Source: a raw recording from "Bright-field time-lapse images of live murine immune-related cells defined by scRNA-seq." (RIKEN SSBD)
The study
The depositors filmed single live mouse cells in bright field, then isolated each with an automated cell picker and profiled it by single-cell RNA sequencing, which gave its type. One set covers three cell lines (T cell, leukemia, hematopoietic progenitor), the other primary blood CD4+ T, CD8+ T and B cells.

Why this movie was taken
It is one recording of many, made to pair label-free images of a living cell with its sequenced type. This cell was assigned to the T cell line; the three lines appear to have been imaged as a mixture (inferred from the file name). Greyscale transmitted light, Nikon Ti2-E inverted microscope, 20x objective, one focal plane; no reporter, so brightness is optical contrast and depends on focus. 30 frames, 1 min apart, 0 to 29 min. The field is a 32 x 32 µm crop, enlarged 4x from 100 x 100 pixels (0.08 µm per pixel as shown), with fixed contrast and no frames dropped or averaged. The crop appears to be re-centred on the cell in each frame (inferred), so travel cannot be read. No treatment is recorded; medium, temperature and substrate are unknown.

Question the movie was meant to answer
What do the outline, size and internal texture of this cell look like over 29 min, and do they change?

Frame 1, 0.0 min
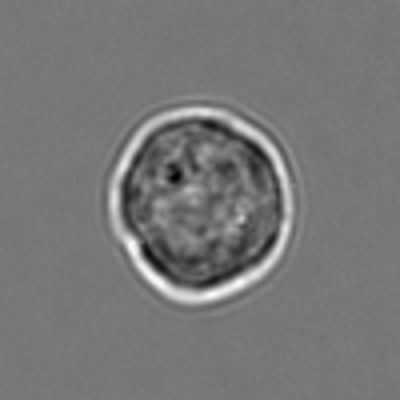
This is a single mouse cell from a T cell line, a lymphoid cell that proliferates in culture. Such cells usually have a large nucleus in a thin layer of cytoplasm holding mitochondria, endosomes and sometimes lipid droplets. Beneath the plasma membrane, a contractile actomyosin cortex sets tension. In other lymphocytes, an evenly tensioned cortex keeps the cell round, while local weakening or actin polymerisation produces blebs, ruffles or a leading edge. No stimulus is recorded, so the movie probes spontaneous behaviour: whether the cortex holds its shape, whether volume changes and how the contents rearrange over half an hour.

At the start the cell is rounded and apparently intact, with a continuous, sharp boundary and no uropod, lamellipodium or cleavage furrow. It spans roughly 13–15 µm, about twice a typical resting blood T cell, as expected of a growing line. Its outline is slightly angular, with a shallow notch on the lower left flank, so cortical tension or protrusion is probably uneven there. The interior is finely mottled, and one compact dark body, perhaps a vesicle or lipid droplet, stands out in the upper left part of the cell. No nuclear envelope can be traced, so the nucleus and cell-cycle stage remain unresolved in this unlabelled view.

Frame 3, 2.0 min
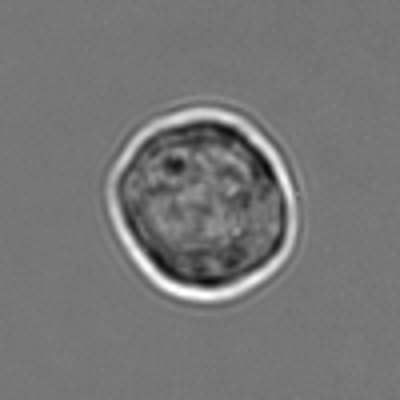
The cell's cortex is actively remodelling: local bulges and dents form and relax within about a minute, while the cell stays about the same size. The lower left notch is gone by 1 min, when a blunt bulge stands out on the right flank below a new indentation. By 2 min this bulge has largely flattened into the outline, and the left flank has become a broad shoulder beneath a slightly concave upper left edge. The peripheral contents turn together by only about 10° from 1 to 2 min, away from the new shoulder, so turning of the whole cell does not explain the reshaping.

The finely textured, organelle-poor look of the bulge would fit cytoplasm pushed into a patch of weakened cortex, then drawn back by actomyosin. A short-lived, actin-driven protrusion is also possible; one frame per minute without an actin label cannot separate them. No front is stabilised, so the cell is not visibly polarised. The mottled contents also rearrange, though focus may contribute, while the dark body shifts by under 1 µm, so it is a persistent structure.

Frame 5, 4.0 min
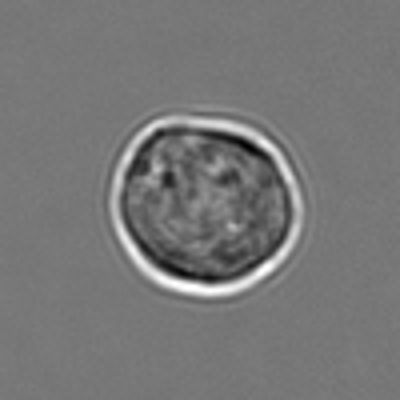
The cortex keeps remodelling without settling on a front. At 3 min the concavity above the left shoulder deepens, and by 4 min it has filled out. The upper left flank now bulges to a blunt corner, while the neighbouring upper edge has flattened. Membrane is thus pushed out in one place as it is drawn in next door, as expected if internal pressure meets uneven cortical tension, though local actin polymerisation could also fill the dent. The cell becomes slightly wider than tall, with only about 2% less projected area.

Inside, the compact dark body drifts about 1.1 µm toward the left flank, some 17° around the cell's centre, while a bright granule on the opposite side and the upper right patch turn only about 4° in the same sense. A slight turn of the contents may contribute, but the larger shift of the body points to local displacement by cytoplasmic flow or motor transport. A second dark body becomes distinct near the left shoulder at 3 min and looks blurred beside the cortex at 4 min; it probably moved through the focal plane rather than forming anew.

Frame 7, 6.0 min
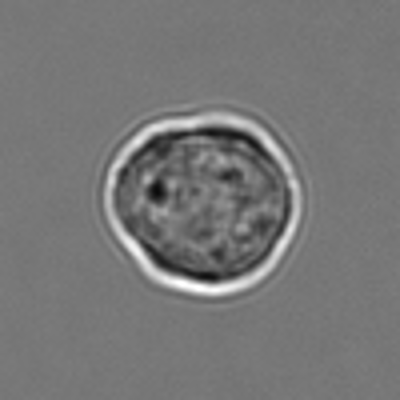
The cortex stays unevenly loaded, and the site of protrusion moves again. The upper edge, flat at 4 min, pushes out by 5 min as a blunt corner beside a sharp indentation. By 6 min this corner has relaxed into a broad dome with only a shallow dent on its left, while the lower left flank has flattened and the left side extends slightly. Overall size hardly changes, so the cell is probably redistributing cytoplasm rather than swelling. A patch going from flat to bulging to relaxing within two minutes fits a bleb-like cycle of cortical weakening and recovery, though brief actin protrusion remains possible.

The compact dark body jumps about 1.7 µm toward the left flank and lower by 5 min, then nearly stops. A dark patch in the upper right interior stays put, again favouring local flow or motor transport over rotation. The body also looks larger and darker, but this could be movement into focus rather than growth.

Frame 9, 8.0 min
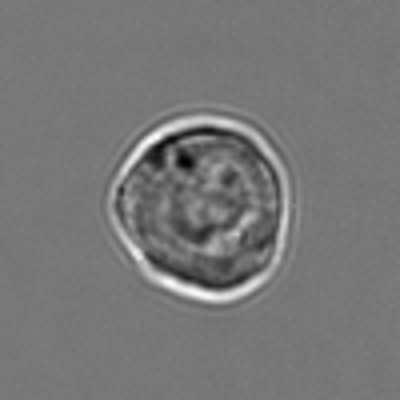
The cortex is now reshaping the whole outline rather than raising one small bulge, and the cell draws in overall. By 7 min the dent in the upper edge is gone, a smooth dome spans the top, the right flank straightens and the left side stands out in a taper. By 8 min the right flank is flatter, the left side has drawn back by about 0.3 µm, and the lower edge pushes out to a blunt corner. The cell goes from wider than tall to about as tall as wide, and its projected area falls by nearly 5%. Contraction along the flanks could press cytoplasm elsewhere or into depth, but the cell's bright rim also thins, so a change in focal level may account for part of the loss.

The compact dark body reverses course, moving about 3.5 µm up and away from the left flank by 7 min, then stopping. The upper right patch hardly moves and the contents as a whole do not turn, which again favours local flow or motor transport. Another dark body is distinct beside the upper left cortex by 8 min, probably brought into focus. A rounded central domain, edged below by dark and bright material, also emerges; it could be the nucleus, but no envelope is resolved.

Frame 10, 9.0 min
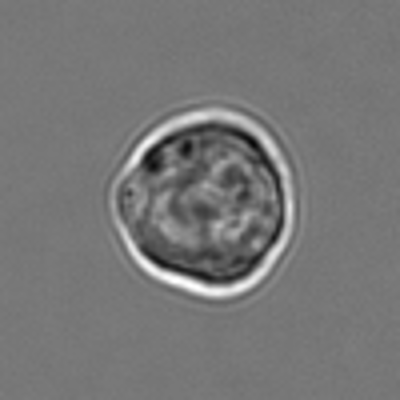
The cortex goes on shifting its load, now gathering the tapered left side into a blunt lobe. The flank just above it has drawn in to a shallow concavity, while the lobe's tip reaches no further out than at 8 min, so the lobe is carved out by its tightening neighbour rather than newly pushed out. The lower right has flattened with a slight dent where it was convex at 8 min. Overall dimensions barely change. The pale lobe, holding one small dark granule now separate from the cortex, would fit yielding cortex filled with organelle-poor cytoplasm, though actin-driven protrusion remains possible.

The compact dark body moves roughly 1 µm toward the upper cortex and looks smaller and paler, probably leaving focus rather than shrinking. Its neighbour becomes more distinct at the cortex. The upper right patch stays in place but spreads, with another dark spot beside it. The dark lower edge of the central domain is lost within this minute, which weakens its reading as a nuclear border; organelles shifting through focus could explain it.

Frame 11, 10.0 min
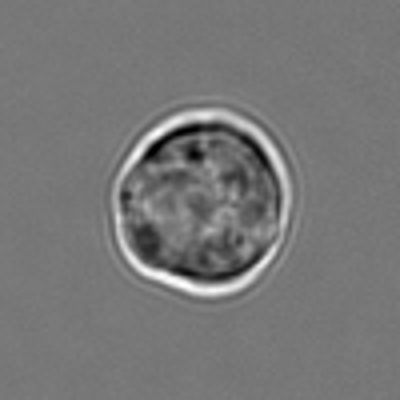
The cortex spreads the narrow left lobe into a broader swelling. The lobe's tip draws back by about 0.4 µm as it blunts, the concavity above it fills, and the lower left flank pushes out to a rounded shoulder beside a shallow dent in the lower edge. The cell's overall dimensions change by less than 0.5 µm, so cytoplasm has probably been redistributed along the left side as the yielding region widened. Slower-recovering cortex could do this, though actin-driven spreading is also possible, and no stable front has formed.

A dark oval patch about 2 by 3 µm now occupies the new shoulder, where the cytoplasm looked uniform at 9 min. It may be an organelle cluster or vacuole carried in with the flow or into focus; formation within a minute is less likely. The lobe's small granule now abuts the cortex. The compact dark body moves about 1 µm and darkens again, supporting the view that its paling was a focus effect. Its neighbour is no longer distinct from the cortical rim.

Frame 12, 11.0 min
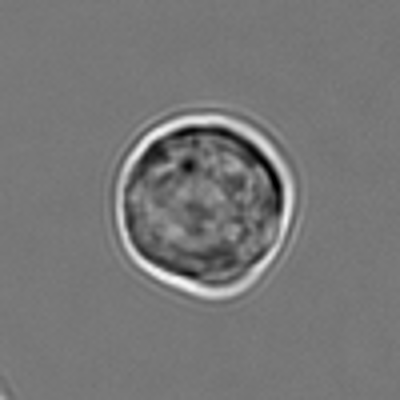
The cortex takes up the left-sided swelling within a minute, while the lower edge yields instead. The left flank is now one smooth curve, and the bottom of the cell has sharpened into a blunt, pale bulge between two flattened stretches. Projected area falls by another 3%, to about 9% below that at the start, so the cell now shows its smallest profile so far. Cytoplasm pressed from a recovering left cortex toward a weaker lower patch and into depth could do this, and local actin protrusion below remains possible. The bright rim has also narrowed since 6 min, so focal level may exaggerate the loss and shrinkage of volume is not established. The swelling did not become a stable front.

The dark oval patch and the lobe's small granule are no longer distinct, so the patch was probably transient crowding or material passing through focus, not a lasting vacuole. The compact dark body moves about 1 µm inward from the upper cortex, while the upper right patch hardly shifts. A curved dark band again underlies the central domain, modestly reviving its reading as the nucleus. A dark spot near its centre persists from 9 min and could be a nucleolus, but no envelope is resolved.

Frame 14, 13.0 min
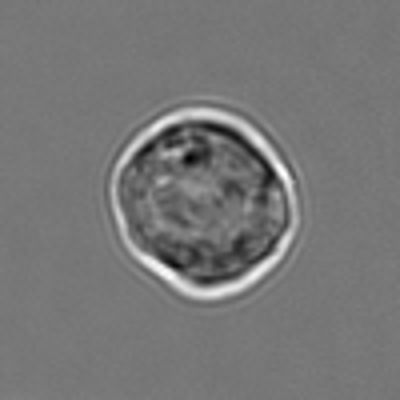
The cortex now tightens along opposite flanks while the regions between them give way, so the cell becomes angular. By 12 min the blunt lower bulge has broadened and the left side is still smooth. By 13 min the upper right flank has straightened and the lower left flank has dented, while the upper left and right sides bulge. The cell widens by nearly 1 µm and lengthens by about 0.5 µm, regaining some 6% in projected area. So quick a return suggests that its smaller profile at 11 min came mostly from shape in depth, tilt or focus rather than lasting loss of volume. Cytoplasm pressed from tense patches into weaker ones would explain the corners, though actin protrusion remains possible.

Dark granular material fills the formerly pale lower bulge by 12 min, so organelles probably followed the cytoplasm into it. By 13 min clumps line the underside of a more uniform central domain, as expected if organelles are excluded from a nucleus. The central dark spot, however, loses definition, which weakens its nucleolus reading. The compact dark body shifts only about 0.5 µm, paling then darkening again, probably through focus.

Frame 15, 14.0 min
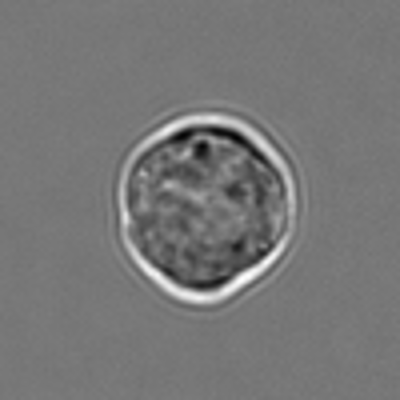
The cortex draws in both sides of the cell while the upper and lower ends hold, so the cell narrows by about 1 µm without lengthening. The left flank becomes nearly straight, the lower left dent seen at 13 min evens out, and the lower right flank flattens into a shallow hollow, leaving a blunt lower end. Projected area falls slightly. True volume loss within a minute is less likely than cytoplasm pressed into depth or a small change in the cell's tilt, which one focal plane cannot show. The lower right hollow suggests that inward tension has moved to the flank opposite the old dent.

The compact dark body moves about 1.4 µm toward the upper cortex relative to the cell's centre, while the upper right patch stays almost still, so the movement is again local. The clumps beneath the central domain disperse, leaving one compact dark spot on the lower right. With that border lost again, it is a poor guide to the nucleus; shifting organelles or focus would explain it.

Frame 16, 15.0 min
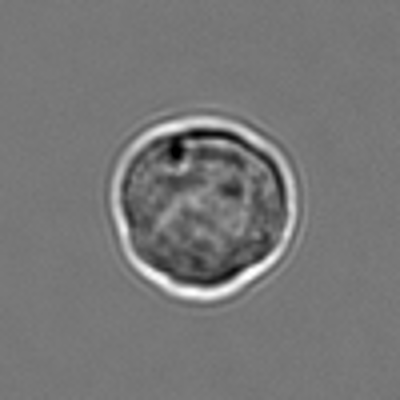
The cortex releases the left side and the cell rounds up again. The upper left flank swells outward into a smooth curve, widening the cell by about 0.7 µm while it shortens by a similar amount. Width regained within a minute supports reading the narrowing at 14 min as cytoplasm shifted or the cell tilting, rather than water loss. Tension probably remains uneven: the lower right hollow persists though shallower, and small dents appear on the upper right and lower left flanks. No leading edge forms.

The compact dark body moves nearly 2 µm along the upper cortex toward the swelling side and now abuts the cortical rim, while the upper right patch shifts only about 0.4 µm. Flow into the yielding region could carry it, as could motor transport; its darkening may be focus. The lower right dark spot is no longer distinct. Pale streaks now cross and partly border the central region; they could be nuclear folds or organelle boundaries, but still trace no closed envelope.

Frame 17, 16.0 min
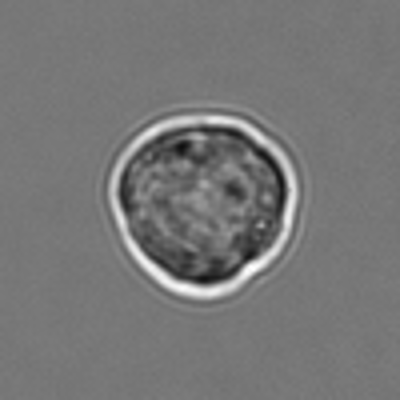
The cortex sharpens its inward pull at two sites on the right while smoothing the left, with almost no change in overall size. The shallow lower right hollow narrows into a distinct notch, the upper right dent becomes more abrupt, and the rim between them bows out as a rounded lobe. On the left, the small dents even out into one long, straight lower flank. Tighter local actomyosin contraction at the notch, with cytoplasm displaced into its neighbours, would explain this; protrusion of the lobe on either side is also possible. The hollow has now lasted since 14 min, longer than most earlier dents, but no polarised front accompanies it.

The compact dark body moves only about 0.5 µm, separates from the cortical rim and pales, so its contact there was brief or a matter of focus. Small bright granules become distinct in the right lobe, probably vesicles or droplets brought into focus. The pale streaks of 15 min are gone, replaced by a fainter arc at lower left, which argues against stable nuclear folds.

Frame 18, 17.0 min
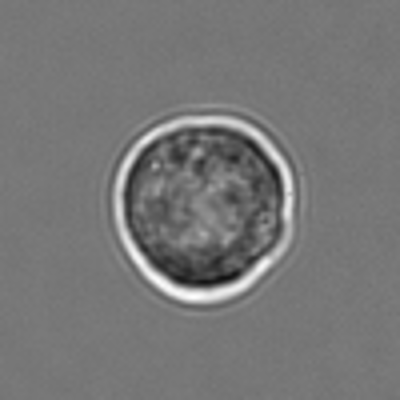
The cortex draws in much of the broad right-sided lobe, leaving a smaller bulge at the lower right, while the rest of the outline rounds up. The notch of 16 min opens into a nearly straight lower flank, with only a shallow bend about 1–1.5 µm further up, and a new dent forms above the remaining bulge. The upper right dent smooths out. The cell narrows by about 0.7 µm and lengthens slightly, so inward tension has probably shifted along the right flank, confining the yielding patch and pushing cytoplasm elsewhere. The bulge's fainter rim suggests a thinner or differently focused edge, which fits a bleb, though actin-driven protrusion remains possible.

The compact dark body moves only about 0.5 µm but turns diffuse, probably leaving focus. The upper right patch also pales nearly in place, and the faint lower left arc is lost, so organelles are shifting in depth or the focal level has changed. The nuclear border remains unresolved.

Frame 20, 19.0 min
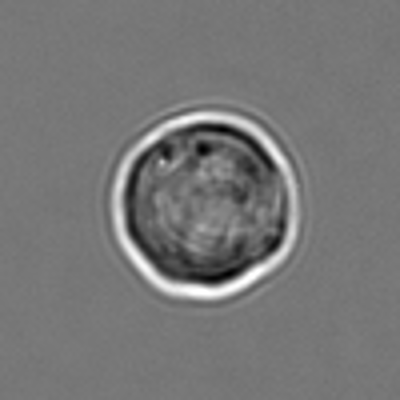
The cortex gives up the right-sided bulge and goes from one local protrusion to several tense facets. By 18 min the bulge has merged with the lower right flank, while the dent above it persists and a small kink forms at the lower left. By 19 min the right flank is smoothly convex, so that dent lasted only about two minutes. Inward pull now shows as a shallow lower right hollow, a slightly concave lower edge and a flattened upper left, with blunt corners between. The cell widens by only about 0.5 µm, so tension has probably been redistributed without swelling, and no front forms.

Two dark bodies near the upper cortex become sharp: one stays put from 18 to 19 min, while the other moves about 1 µm to the left rim. Either could be the compact body followed earlier, so its track is now uncertain. Curved streaks edge the central region, but they follow the outline and could be diffraction rather than a nuclear envelope.

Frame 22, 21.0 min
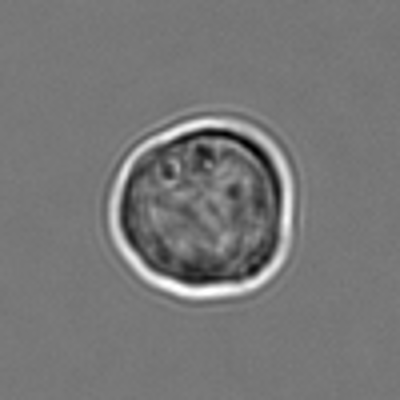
The cortex lets the lower right hollow fill out while drawing in two other sides, so the cell's uneven tension again changes place. The hollow flattens by 20 min and becomes a rounded corner by 21 min. Meanwhile the right flank above it goes from convex to nearly straight, and the flattened upper left deepens into a shallow concavity. The upper left pull thus persists while the lower right yields, as expected if contraction presses cytoplasm toward relaxing cortex; actin-driven protrusion at the corner is still possible. From 20 to 21 min the outline and much of the interior shift by roughly 6–12° in the same sense, so a slight turn of the whole cell may contribute. The cell shortens by about 0.5 µm, too little to separate volume loss from tilting or thickening.

The left dark body leaves the cortical rim, moving about 1.7 µm by 20 min, then gains a bright surround. Its neighbour shifts far less and loses its compact form. The surround could be a focus effect, so it does not identify a vacuole. The central region's curved streaks give way to oblique bands by 21 min, weakening any reading of them as a stable nuclear border.

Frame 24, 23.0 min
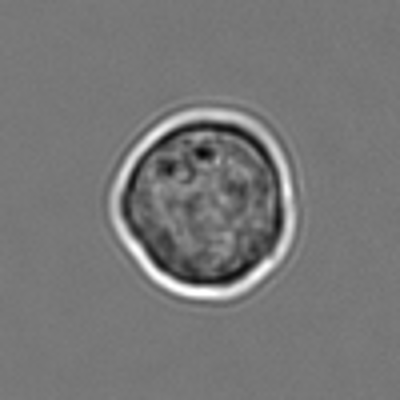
The cortex releases the upper left side after holding it inward for several minutes, while tension reappears along both lower flanks. At 22 min the upper left concavity is still present but shallower, and the right flank has rounded out. The left side now juts out by about 0.3 µm more than a minute earlier, over a long, nearly straight lower left flank that ends in a blunt lower tip. By 23 min this left-hand bulge has drawn back, the upper left has filled into a broad dome, and the former lower right corner has flattened beside a small kink. The cell lengthens by about 0.7 µm while its width rises and falls again by 0.3–0.5 µm, so contraction below probably pressed cytoplasm first sideways and then upward into yielding cortex; slight tilting could contribute, and no front forms.

The two upper dark bodies stay within about 1 µm of their earlier places and sharpen at 22 min, when the left one loses its bright surround, favouring a focus effect or a neighbouring vesicle. A ring-like structure between them shifts inward by about 1 µm, perhaps a vesicle. The oblique central bands are gone, so they were not lasting nuclear features.

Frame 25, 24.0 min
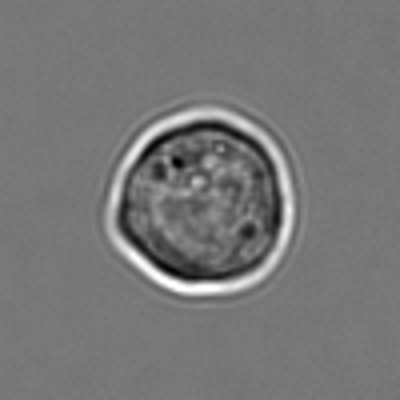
The cortex smooths the lower right while the straight lower left flank persists, now ending in a sharper left-hand corner. The lower right kink and flattening at 23 min have become a round curve, and the upper left dome has flattened with a faint dip, leaving a blunt crest at the top. Overall size changes by only about 0.2 µm, so cytoplasm was probably redistributed from tightening toward yielding cortex. The left corner could also be a small actin-driven protrusion, but it is not yet a front.

The upper dark body travels about 2.2 µm leftward while its neighbour shifts about 0.7 µm, so they close to under 2 µm apart. The contents as a whole turn by only about 7° in the same sense, and the outline by a similar amount, so a slight turn of the cell probably contributes. The upper dark body swings through nearly 30°, however, which needs local flow or motor transport as well. The ring-like structure moves about 1 µm further inward and gains a bright centre, supporting a vesicle or droplet. A lower right dark body sharpens, probably coming into focus. The smoother central region beneath these granules could be nucleus, but no closed envelope is visible.

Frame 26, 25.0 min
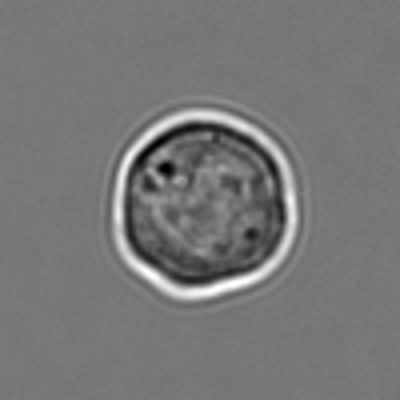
The cortex takes back the left-hand corner within a minute, so it was not a developing front, and inward tension now shows on both lower flanks. The left side is nearly straight, the lower left flank has become slightly concave, and the lower right has gone from rounded to shallowly dented, leaving a blunt bulge between them. Overall dimensions change by only about 0.3 µm, so contraction on either side probably pressed cytoplasm into the yielding lower cortex; actin-driven protrusion there remains possible.

The two upper left dark bodies and the bright-centred vesicle or droplet each shift 1–1.5 µm leftward, the dark bodies also downward. The upper right patch and the lower right dark body barely move, so shared local flow fits better than rigid rotation or independent transport. A pale arc at the lower left of the smoother central region, faint at 24 min, is now clearer. It could be part of the nuclear border, but no closed envelope is visible.

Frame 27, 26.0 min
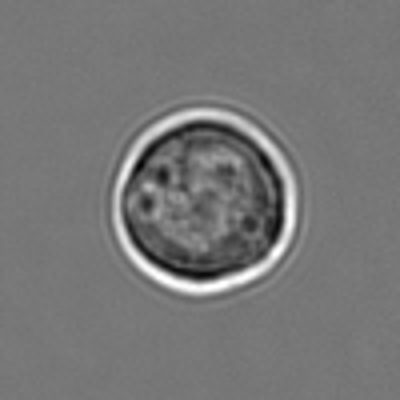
The cortex releases its inward pull at the lower left, and the cell becomes rounder there. The concave flank fills to a smooth curve and the blunt lower bulge recedes by about 0.3 µm at almost unchanged width. The lower right flattening persists beneath a small right-hand corner, and the left side bows out slightly. Projected area falls by about 4%, so besides passing into relaxing cortex, some cytoplasm has probably moved into depth, or the cell has tilted. No front forms.

The peripheral contents now turn together, by about 14°. The left dark body moves about 1.6 µm down along the flank and its neighbour about 0.7 µm, while the upper right patch and the lower right dark body rise about 1 and 0.7 µm. The fine texture between them turns by the same amount, so this is a shared rotation rather than separate transport of each body. The outline does not clearly follow, and the core turns less, so the contents probably slip beneath the cortex, although reshaping could mask a turn of the whole cell. The bright-centred vesicle or droplet is no longer distinct, probably out of focus. The pale arc fades, although the smoother central region keeps a darker lower left border, so the nucleus remains only a possible reading.

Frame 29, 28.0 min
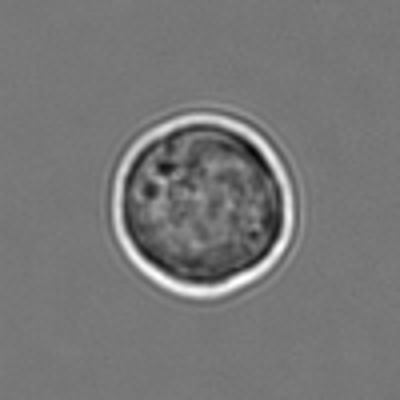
The cortex keeps shifting its tension without polarising the cell. By 27 min the lower right has filled to a nearly even curve, while the upper left is flat and ends in a blunt corner. By 28 min that corner has rounded out, leaving a shallow dent above it, and a small notch appears at the lower right. The outline is now close to circular. Its width and height change by only about 0.3 µm, with projected area down a further 2%, so brief local contraction, with cytoplasm displaced into yielding patches, remains the likeliest cause.

The peripheral contents turn back: the texture outside the core rotates by about 9° from 26 to 27 min and 7° from 27 to 28 min, opposite to the turn at 26 min, while the outline barely rotates. The left dark body rises about 1 µm by 27 min and its neighbour about 0.5 µm. The lower right body drops about 1.2 µm by 28 min, in keeping with this turn, after a slight opposite rise at 27 min. It also shrinks and gains a bright surround, so its identity or focal depth may have changed. Reversal within a minute argues against steady rotation and fits contents swinging back and forth beneath the cortex. The smoother central region becomes mottled again, leaving the nucleus unresolved.

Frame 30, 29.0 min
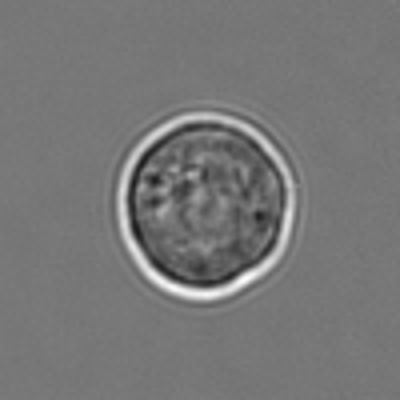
The cortex deepens its inward pull at the lower right, so the small notch of 28 min becomes a clear indentation, displaced about 1 µm toward the right flank. The upper left dent evens out, while the upper right flattens into a blunt corner. Width and height change by only about 0.3 µm, so tension has again probably been redistributed without swelling.

The contents turn again in the sense seen at 26 min, by about 14° for the peripheral texture: the two left dark bodies descend by about 1 µm as the lower right body rises about 1.5 µm. The notch moves the same way, but the rest of the outline is too round to show whether the whole cell turned, so turning of the cell and slipping of its contents beneath the cortex both remain possible.

Over 29 min, this T-line cell remained rounded, with transient cortical deformations and mobile contents. Its projected area ended about 6% below its starting value, after dipping by 9% at 11 min and partly recovering, which is too small and reversible to establish shrinkage from one focal plane. It neither divided nor formed a stable front, and its nuclear border stayed unresolved.

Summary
This T-line cell behaves as a rounded body whose cortex is tensed unevenly. Actomyosin contraction in one patch probably presses cytoplasm into a more yielding neighbour, then the site moves. From 0 to 6 min, notches and blunt bulges formed and relaxed within one to two minutes, while the lower left flank stayed drawn in until about 8 min. The left side stood out most at 6–7 min, narrowed to a pale lobe at 9 min and broadened at 10 min, and the cortex took it back by 11 min. The cell became angular at 13 min, narrowed at 14 min and rounded up at 15 min. Hollows on the lower right (14–17 min) and upper left (19–22 min) lasted longer. By 26–28 min the outline was nearly circular, before an indentation deepened on the lower right at 29 min. Dark bodies, perhaps vesicles or lipid droplets, moved up to about 3.5 µm in a minute, reversing, pausing and passing through focus. Some moved alone, as expected of local flow or motor transport; at 26–29 min the peripheral contents swung together by 7–14° per minute. No deformation became a stable front, and the cell did not divide.

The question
The movie answers this partly. The outline is clear: it is rounded but changes constantly, with a lower left notch at 0 min, a left lobe at 9 min, shallow dents at 15 min, straight lower flanks at 23 min and a lower right indentation at 29 min. The cell stays about 14–16 µm across its outer edge. Its projected area, about 159 µm² at the bright rim at first, falls to 145 µm² at 11 min, recovers to 157 µm² at 25 min and ends at 149 µm². The rim narrows when the area is small, so focus contributes, and depth is unseen; neither shrinkage nor regrowth is established. Two other cells of the line filmed the same way fluctuate at least as much. The mottled texture changes clearly, but apart from tracked bodies and shared turns, focus and true rearrangement cannot be separated. The nucleus is unresolved, and one cell cannot show what typifies its line.

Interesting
1. Deformation is not spread evenly. The lower left flank is flat or drawn in most often (0–8, 13 and 22–24 min), with the left side bulging beside it at 3, 6–9 and 22 min; the lower right flank is drawn in at 14–17, 19 and 29 min. This could mark contractile patches and weak latent polarity. Confidence is low, because the contents, and perhaps the cell, turn. Myosin and F-actin reporters with fixed surface beads would test it.

2. The left lobe at 9 min looks pale, holds one small granule, and broadens before being taken back by 11 min. Blebs retract once a new actin cortex assembles and contracts (PMC3989058), so this fits a bleb-like bulge with delayed cortical recovery, though it was carved out by its drawn-in neighbour rather than newly pushed out at 9 min. Confidence is moderate for a transient bulge, low for the mechanism. Membrane and actin labels at 1–5 s intervals, with myosin inhibition, would test it. Arp2/3 inhibition alone could mislead, because partial Arp3 loss itself triggers blebbing in primary T cells (PMC7028084).

3. The peripheral contents turn together by about 14° at 26 min, back by about 9° and 7° over the next two minutes, and forward by about 14° at 29 min. The outline does not clearly follow at 26–28 min, which hints that contents slip beneath the cortex. Confidence is high that they turn together, low for the cause. Nuclear, lipid droplet and lysosome dyes with surface beads in fast z-stacks would identify the bodies and separate turning of the cell from slipping within it; microtubule depolymerisation would test motor transport.

